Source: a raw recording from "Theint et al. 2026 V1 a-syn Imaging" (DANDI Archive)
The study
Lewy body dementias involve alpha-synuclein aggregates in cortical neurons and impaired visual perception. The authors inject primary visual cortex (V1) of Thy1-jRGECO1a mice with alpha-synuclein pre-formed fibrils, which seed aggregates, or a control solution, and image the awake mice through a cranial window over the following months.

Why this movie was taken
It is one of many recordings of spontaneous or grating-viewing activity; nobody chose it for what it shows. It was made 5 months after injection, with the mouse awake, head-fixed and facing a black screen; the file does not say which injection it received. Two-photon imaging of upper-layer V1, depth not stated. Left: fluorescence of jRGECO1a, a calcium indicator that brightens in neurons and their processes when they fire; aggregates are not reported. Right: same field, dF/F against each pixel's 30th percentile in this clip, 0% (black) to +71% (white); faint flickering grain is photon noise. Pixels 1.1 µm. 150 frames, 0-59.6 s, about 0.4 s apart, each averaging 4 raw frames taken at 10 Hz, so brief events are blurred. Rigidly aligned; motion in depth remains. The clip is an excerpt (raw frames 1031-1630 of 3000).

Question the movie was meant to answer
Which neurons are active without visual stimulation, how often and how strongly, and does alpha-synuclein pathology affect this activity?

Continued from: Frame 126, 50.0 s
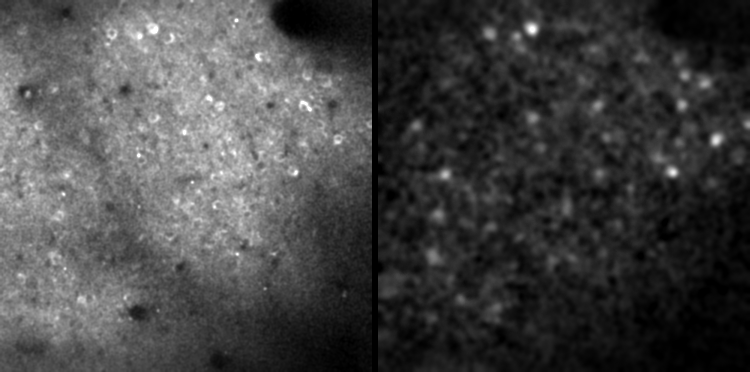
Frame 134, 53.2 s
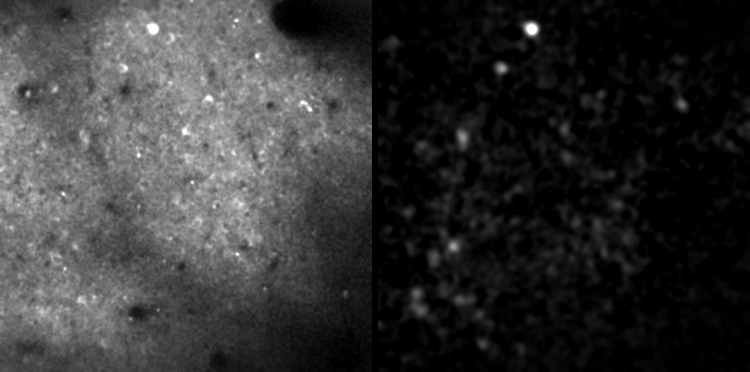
V1 stays in a more active state, with neuropil peaks of about 15% at 50.4 s and 13% at 51.6 s, while individual cells burst on their own schedules beneath them. A soma near the upper-left edge is visible at 51.2 s, peaks at 51.6 s and dims at 52.0 s, as expected when firing drives calcium up and clearance follows. A central-upper ring cell jumps to the display ceiling at 51.6 s, stays there at 52.0 s and fades by 52.4 s, also fitting a burst.

The bright upper-field soma bursts repeatedly. Strong at 50.0-50.4 s and again at 51.2 s, it collapses at 51.6 s and is silent at 52.0-52.4 s, just when the neuropil and those other cells are high, then returns as a ring at 52.8 s and a filled disc at 53.2 s. It keeps exactly the same centre and nearby landmarks do not change, so its firing, not the plane, probably varies; a strongly active soma saturates the display and hides its dark nucleus.

By 53.2 s neuropil drops toward baseline, most deeply on the right, and a lower-centre soma loses most of its signal within 0.4 s, as a burst ends and shared drive wanes. The lower right-hand soma from 50.0 s had already faded by 50.8 s.

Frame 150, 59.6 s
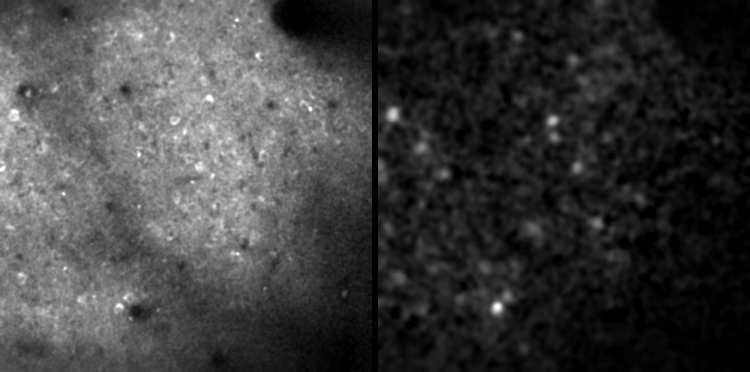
V1 ends the excerpt as it began, with scattered, rapidly changing somatic activity, after one more shared lull. The bright upper-field soma fades through 53.6 s and is lost by 54.4 s while a ring-shaped neighbour lights up for about 0.8 s. That neighbour is near baseline by 55.2 s, compatible with calcium clearance after a burst.

A lower-left soma fires more slowly: it keeps its place from 54.4 s, weakens slightly, then brightens to a peak at 56.4 s. A left-edge soma is strong at 55.2 s, weak at 56.4 s and strong again at 58.4 s, probably through repeated bursts.

At 57.2-57.6 s neuropil and nearly all somata fall together, the neuropil to 9% below baseline, least on the right, with puncta and vessel gaps unchanged, so the network has probably paused again. Neuropil rebounds by 58.4 s with a strong lower-centre soma, which has weakened by 59.6 s as upper-left, central and lower-left neurons dominate. Across the minute, cells fire in short bursts within a network whose shared drive rises and falls; bursts closer than 0.4 s cannot be separated, and nothing here tests an effect of synuclein.

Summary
In upper-layer V1 of this awake mouse, probably pyramidal neurons brighten when spikes admit calcium and dim as it is cleared and the indicator releases it. With only a black screen in view, firing was sparse and scattered: usually about four somata clearly stood out at a time, and about a dozen at the busiest moments (0.0, 29.6, 37.6, 38.8 s). The set turned over within a second or so, in keeping with an indicator that halves in 0.11-0.18 s in these mice under light anaesthesia (PMC6181368). Some neurons recurred, such as the upper-left soma at 8.0-10.8 and 16.0 s. Good burst examples are the upper-right ring cell (36.8-38.0 s), a left-side soma (41.2 and 42.4-42.8 s), a central neuron (43.2-44.4 s) and a right-hand soma (48.4-49.6 s). Over this ran field-wide swings: neuropil peaked at 23.6, 34.0, 41.2 and 50.4 s and fell below baseline for 0.4-1.2 s at 1.2, 9.6, 11.6-12.4, 17.2, 35.2-35.6, 39.6-40.4, 48.0, 49.2-49.6 and 57.2-57.6 s, when almost no soma was active. Bright puncta and vessel gaps kept their contrast through these lulls, with a small dip only at 17.2 s, so they are probably shared silences, not brain movement in depth.

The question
Largely for activity; not at all for pathology. Which: the movie identifies individual active neurons without visual stimulation, about 125 with at least one clear transient in the minute. How often: a median of two transients per active cell in the minute, up to ten, a lower limit because 0.4 s averaging merges bursts; never-active cells are uncounted. How strongly: many somata reach the +71% ceiling, so clipping, averaging, neuropil mixing and a baseline raised in frequently active cells prevent reliable amplitudes. Alpha-synuclein: one animal of unknown injection, without an aggregate label or comparison, says nothing either way. That needs recordings from both groups with aggregates labelled.

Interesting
1. The whole patch pauses and rebounds, most sharply from 11% below baseline at 40.0 s to 17% above at 41.2 s. In mouse V1, neuropil activity unrelated to the stimulus is coherent over at least 200 µm (PMC5519560). That the swings are calcium is fairly certain; whether arousal, movement or cortical state drives them is unknown. Pupil, locomotion and field-potential recording would tell.

2. Active sets recur. A left-edge and a left-of-centre soma 110 µm apart are bright together at 0.0, 32.8-33.2 and 43.6-44.8 s, and strongly correlated pairs are several times commoner than after shifting the traces in time, even for cells hundreds of µm apart. This fits ensembles like those known from spontaneous activity in layer 2/3 (PMC8376248). Confidence is moderate from one minute; longer recordings would test it.

3. Small bright puncta keep their places and brightness while the neuropil's calcium swings. That makes vertically running dendrites less likely than indicator trapped in lysosomes, which is known in these mice (PMC6181368), or lipofuscin. Their steadiness is fairly certain, their identity a guess. Lysosomal staining and imaging mice without the indicator would test it.

